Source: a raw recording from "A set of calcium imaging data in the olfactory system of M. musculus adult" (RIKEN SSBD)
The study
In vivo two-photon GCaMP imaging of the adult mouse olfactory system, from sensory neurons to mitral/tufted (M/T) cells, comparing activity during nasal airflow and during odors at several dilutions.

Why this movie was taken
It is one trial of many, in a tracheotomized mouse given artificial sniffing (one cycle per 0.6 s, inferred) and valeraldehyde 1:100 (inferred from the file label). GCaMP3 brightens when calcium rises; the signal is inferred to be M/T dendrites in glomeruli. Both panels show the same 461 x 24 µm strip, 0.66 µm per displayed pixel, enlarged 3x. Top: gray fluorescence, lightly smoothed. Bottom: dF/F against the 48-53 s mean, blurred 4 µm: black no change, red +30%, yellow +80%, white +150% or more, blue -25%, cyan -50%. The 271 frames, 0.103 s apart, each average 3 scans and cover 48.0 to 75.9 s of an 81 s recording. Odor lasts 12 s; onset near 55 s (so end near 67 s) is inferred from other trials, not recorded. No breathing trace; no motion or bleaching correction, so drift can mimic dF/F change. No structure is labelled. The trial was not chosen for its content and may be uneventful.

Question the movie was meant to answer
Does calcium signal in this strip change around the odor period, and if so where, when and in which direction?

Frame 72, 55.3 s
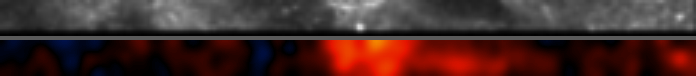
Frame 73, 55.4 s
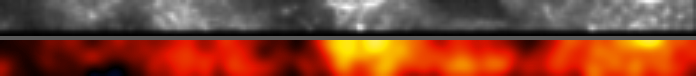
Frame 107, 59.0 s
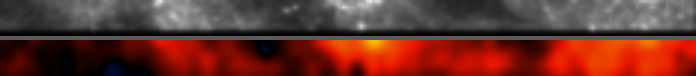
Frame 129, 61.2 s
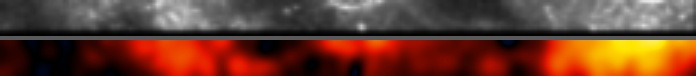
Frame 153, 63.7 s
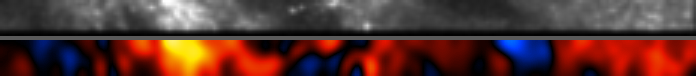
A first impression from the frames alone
The glomerulus that lags most at onset switches off last, the reverse of a simple affinity ranking. Seen: mid-strip leads at 55.3 s and the far end and first patch follow by 55.4 s. The first patch begins weaker and later lags in phase. At odor end, mid-strip and the far end fall first while the first patch continues. Established: stronger or higher-affinity input usually recruits a glomerulus earlier, and a falling odor concentration should leave the most sensitive glomerulus active longest. Together these predict that the earliest glomerulus should be the last off, which is not what happens. Inference: the first patch may receive a sensitive receptor whose neurons are blunted at 1:100 (strong adaptation, depolarization block or presynaptic inhibition) and recover as the odor clears. Alternatively its receptor may sit where odor arrives and clears slowly, or odor may unbind slowly. This would make the late surge a concentration effect and not a true OFF response.

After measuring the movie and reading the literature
One glomerulus stays active after odor ends
When a strong smell is switched off, one of three compared patches in a mouse's olfactory bulb stays active for several seconds and pulses later in each sniff, in all four trials of the same strip, while the other two go quiet at once; why is not known.

The deciding tests are missing: all four movies show one strip at one dilution, with no blank-air trial and no receptor-neuron recording. Cause is therefore untested.

What is seen. Mid-strip rises first in 4 of 4 trials, by 52-92 ms, below one frame. The first patch (P1) is not last at onset: it ties with the far end in 4 of 4. The title's 'lags most at onset' fails; only its later sniff phase is late, by 138-172 ms behind mid-strip. At odor end mid-strip and far end collapse within about half a second and P1 switches off last in 4 of 4.

P1's mean after odor exceeds its late-odor mean in 4 of 4, but clearly only in the two trials that moved most, 12 and 13. In the stable trials 11 and 15 the rise is 0.08, comes mostly from filled troughs, and sniff amplitude falls; movie 11 does not exceed its own mid-odor level. 'Persists, sometimes grows' is the fair description. Sideways drift accounts for at most 0.043, and subtracting the neighbour leaves the rise; axial motion was not measured.

P1's post-odor pulses come later in the sniff in 4 of 4, by 119-177 ms relative to mid-strip from mid-odor to post-odor. The change is abrupt at offset in 11 and 15 and had mostly happened before offset in 12 and 13. Mid-strip's airflow phase, unchanged from before odor to after, shows the clock did not slip. Three-scan averaging and display gamma could alter sizes but not this shift.

What is inferred. The order is not paradoxical, because latency and persistence need not both follow affinity once adaptation, inhibition or clearance differ. Continued sniff-locking, at 5-9 times the pre-odor airflow amplitude, argues for residual odor or an unmasked sniff-driven input. Recovery from blunting or inhibition explains growth (about 45%); slow clearance explains a late, fading tail and fits the stable trials nearly as well (about 33%). Against neighbour inhibition, P1 and far end vary together within odor in 3 of 4 trials. The first reader's sensitive-receptor version is one of several open readings.

In print. PMC13066794 reports OFF activity in mouse mitral/tufted glomeruli with nearly exclusive ON and OFF sets; PMC11908152 reports sensitive glomeruli that weaken at high concentration. What may be new is a later sniff phase after offset in a glomerulus that was ON, but I read passages only and could not reach the source paper, which may plot these traces. I score it a repeatable, modest case of a known kind in one field.

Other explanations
(1) Release of inhibition from neighbours, proposed for mouse OFF responses in PMC13066794: part of the 45%. For: P1 persists or grows as the neighbours stop. Against: no inverse covariation in 3 of 4 trials.
(2) Slow clearance or slow unbinding at P1's receptors, about 33%. For: late phase in odor, later after it, about 6 s tail, troughs filling in with falling sniff amplitude in 11 and 15. Against: first rise no later than the far end's (4 of 4); mean above late odor in 4 of 4, and large in 12 and 13.
(3) Contaminant, second odorant or valve change at offset, about 14%. No blank trial. For: one region only, different phase.
(4) Motion or focus, about 4% for persistence itself. Sideways drift gives at most 0.043. Axial movement was not measured and may explain why 12 and 13 are larger than 11 and 15.
(5) Intrinsic rebound or slow indicator decay, about 4%. Decay cannot raise the mean; the other regions decay in about 0.5 s.

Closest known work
Nearest: PMC13066794 (opened by keyword passages). Same: mouse mitral/tufted glomerular dendrites active after odor offset while ON glomeruli fall, with release of inhibition proposed. Differs: ON and OFF sets nearly exclusive there; here one glomerulus is ON and then persists or grows. Left as new, if anything: the later sniff phase after offset in the same glomerulus, not seen in the passages read.
PMC11908152 (opened): mitral/tufted glomeruli that rise then fall with concentration, more so in sensitive ones. Same: predicts regrowth on falling concentration. Differs: concentration steps, no offset dynamics in passages read.
PMC3578271 (opened): OFF responses in juxtaglomerular neurons; other cells, no phase in passages read.
PMC8059884 (opened): glutamate input with prolonged return after offset and slow facilitation.
PMC3610170 (opened): sniff changes can mimic offset responses; here sniffing is artificial and its phase stable.
PMC7335155 (opened): receptor antagonism in mixtures; nothing on offset found.
Not opened: PMC9352350, PMC6597857, PMC4585128.

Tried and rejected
P1 last at onset: rejected, tied with far end in 4 of 4. Sideways drift as cause: rejected, at most 0.043 against 0.39-1.02. Neighbouring-patch signal as cause: rejected by subtraction. Sniff clock slipping: rejected by mid-strip's airflow phase and by assumed periods 0.599-0.602 s. Abrupt phase jump in all trials: rejected, 2 of 4. Stronger sniff pulses after odor in all trials: rejected, 2 of 4. Trial-wise competition of P1 and far end: 1 of 4. Same-pixel ON and OFF: inconclusive, because raw correlations follow baseline brightness. Bright cycles at 65.8 s (12) and 61 s (13) affect P1 and far end together and were treated as unusual sniffs (inference).

Could processing have produced it? 3-scan averaging (103 ms) limits onset order but not a 100-200 ms phase shift in a fit over several cycles. Gamma and unknown offset change amplitudes, not the sign of growth or phase. dF/F baseline choice cannot, since growth compares two later windows. The 24 um strip and 48-76 s excerpt hide the rest of the glomerulus and any later events.

Changed from my first draft: far-end lead is 52-92 ms, not 68-92; post-odor amplitude is 5-9 times pre-odor, not 2-9.

